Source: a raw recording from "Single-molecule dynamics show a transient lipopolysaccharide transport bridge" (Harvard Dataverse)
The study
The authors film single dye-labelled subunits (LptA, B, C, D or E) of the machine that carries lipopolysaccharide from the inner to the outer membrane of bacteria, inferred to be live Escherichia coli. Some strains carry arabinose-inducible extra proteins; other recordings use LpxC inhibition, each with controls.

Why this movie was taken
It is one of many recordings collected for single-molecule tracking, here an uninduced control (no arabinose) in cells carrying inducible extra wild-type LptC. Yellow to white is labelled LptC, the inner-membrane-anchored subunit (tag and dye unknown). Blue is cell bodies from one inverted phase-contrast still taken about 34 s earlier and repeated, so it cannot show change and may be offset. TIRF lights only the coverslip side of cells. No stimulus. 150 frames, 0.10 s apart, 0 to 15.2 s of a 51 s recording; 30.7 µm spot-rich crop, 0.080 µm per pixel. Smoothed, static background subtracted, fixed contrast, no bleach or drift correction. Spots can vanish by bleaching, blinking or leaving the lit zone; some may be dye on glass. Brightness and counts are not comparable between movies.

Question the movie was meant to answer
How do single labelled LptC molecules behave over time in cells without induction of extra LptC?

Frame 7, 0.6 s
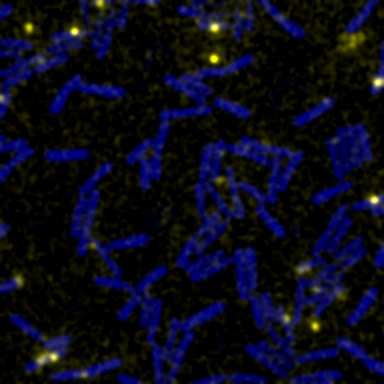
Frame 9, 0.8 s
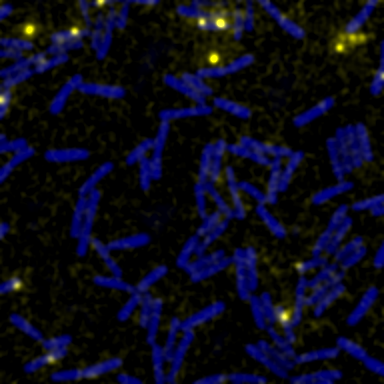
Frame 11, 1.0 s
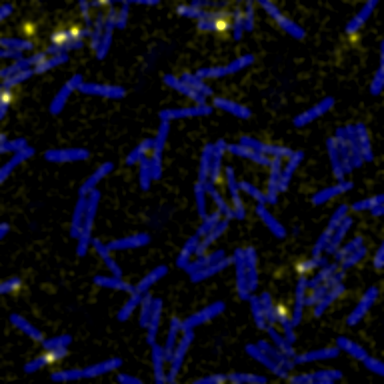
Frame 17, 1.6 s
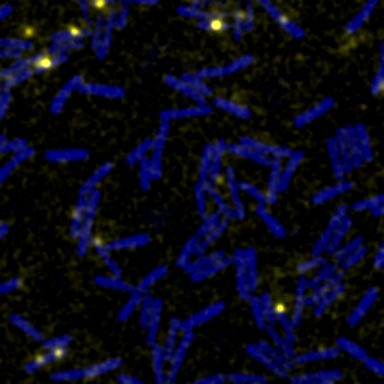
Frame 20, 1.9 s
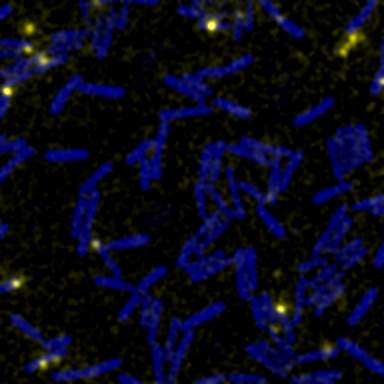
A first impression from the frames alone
One cell pole keeps mobile LptC corralled for many seconds, without tight holding. Seen: this cell end is lit in most sampled frames from about 0.6 to 3.5 s and again from about 9.1 to 15.0 s, more than most other cells. The signal shifts repeatedly but nearly always stays within roughly 0.8 µm of the pole. Inference: over about 6 s, a protein diffusing at the cautious 0.1 µm²/s used in the notes would typically spread about 1.5 µm, and the rod appears to continue beyond the crop, so LptC should have had room to leave. This looks like a third behaviour, neither fixed nor freely roaming: polar corralling, loose tethering, or a pole that receives successive molecules. The notes treat the episodes separately. Membrane curvature shortens projected steps at a pole, and leaving the crop would hide departures.

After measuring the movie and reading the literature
Polar LptC looks freely mobile, with brief stops
In one bacterium, a labelled LptC spot near one cell end ranged about as far as free movement on a rod-shaped membrane would allow and stopped briefly twice, so this movie gives no good evidence that the pole corrals it.

The tests that would settle a polar corral could not be run: no uncropped recording, no whole cell outline, no control protein. What follows concerns one cell, cut by the crop edge.

LptC anchors the lipopolysaccharide bridge in the inner membrane. The first reader saw labelled LptC linger at one cell end and proposed a third behaviour, corralled but not held.

The spot is real. It is lit in 26 of 31 frames (7-37) and 56 of 60 (90-149), with about 5 s of nothing detectable in between. It crosses the cell width and dims toward the sides, as expected in TIRF. Two details need correcting: 22 of 82 detections lie beyond 0.8 µm, reaching 1.18 µm, and the spot is twice held within 0.02-0.03 µm, at frames 94-99 and 130-135.

The corral is not needed. The reader's 1.5 µm is a flat two-dimensional figure; along the axis the same D gives about 1.1 µm, and the cell ends at the pole. In capped-rod simulations matched for step size, the observed range or less occurs in 19-30% of runs, or 25-33% with random stops; the first episode in 16-35%. Extent is ordinary among 31 similar tracks (23rd and 35th percentile).

Some measurements lean the other way. Apparent diffusion halves between 0.1 and 1 s, and only 8-21% of matched runs have so low a 1 s MSD; one piece has Rg at the 13th percentile. This is weak for a cell picked by eye, but leaves a corral possible at about 7%.

The stops are firmer. Matched free diffusion gives two in 0 of 1500 runs; across five movies 21 of 106 mobile tracks stop, against about 1.2-1.5 expected. Linking a moving spot to a stuck neighbour could inflate the population count. Stops were rarer with extra LptC, but this depends on the threshold and largely on one movie. Their cause, bridge engagement or another, is untested. One stopping point was revisited, which random stops also give in 5-16% of runs with two or more stops.

Projection, 0.1 s averaging and the crop matter. Projection shortens steps at a pole and blur shrinks them; both were simulated. The crop hides everything beyond 1.7 µm, so the 5 s gap cannot be interpreted, and the field was chosen as spot-rich.

The source paper could not be opened; its title announces a transient bridge. The nearest paper opened is PMC5147803, confined TonB motion with curvature simulations. Nothing secure is left as new.

Verdict: description partly right, corral not supported; diffusion with brief stops, about 80%.

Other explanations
1. Polar corral or loose tether (about 7%). For: both visible episodes of this 1 cell stay in the end 1.2 µm; low 1 s MSD (8-21%). Against: range reproduced by unconfined simulations; MSD rises again at 2-3 s to 0.15-0.19 µm²; ordinary extent.

2. A pole that receives successive molecules preferentially (about 4%). For: two episodes 5 s apart. Against: n = 2 in one cell; the hidden part was not seen.

3. Two fixed capture sites revisited (about 5%). One return within 50 nm; simulations with random stops give a return in 5-16% of runs with two or more stops; in five movies 6 of 66 departures returned, some in mostly immobile tracks.

4. Drift, stuck dye or display artefact (under 3%). The spot crosses the cell and dims at its sides; the blue layer is static.

The same molecule leaving and returning in the gap is compatible with the best explanation and cannot be tested.

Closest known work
PMC5147803 (passages opened) is the nearest paper opened: single-molecule tracking of TonB, an inner-membrane protein, in live E. coli with simulations of cell curvature and exposure blur; confinement to about 0.27 µm radius. Same: protein class, method, need for a geometric null. Differs: not LptC, faster imaging, not specific to poles in the passages read. What is left as new here: nothing secure.

PMC3183067 (passages opened): projected tracks on tubular membranes underestimate diffusion by 25-50%. Same geometric bias; neuronal or artificial tubes.

PMC12498426 (passages opened): LptC biochemistry; cites the source paper and calls bridge contacts transient; no tracking in the passages read.

PMC12594526 (passages opened): RNase E and LacY tracking in E. coli; no polar confinement test in the passages read.

PMC9374337 and PMC10513214 (abstracts only): slower protein diffusion at E. coli poles.

PMC13742822, PMC12738788, PMC10794137 (opened): no relevant LptC tracking found.

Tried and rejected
Corral from range: free diffusion not rejected. Unusual extent: no. Revisited sites: not beyond chance. Saturation as cause of the stops: no. Free diffusion alone as cause of the stops: rejected at matched step size. Pole against mid-cell: too few tracks. Fewer stops with extra LptC (side test, not planned): 17 of 51 mobile tracks uninduced, 4 of 55 induced, Fisher p 0.001; but p is 0.011 and 0.15 at looser thresholds, tracks are not independent, movies are 3 against 2, and one movie (11 of 29) supplies most stops; a lead only. The measurements do find visible immobile spots (D 0.012, Rg 0.08) and wide rovers (extent to 2.07 µm).

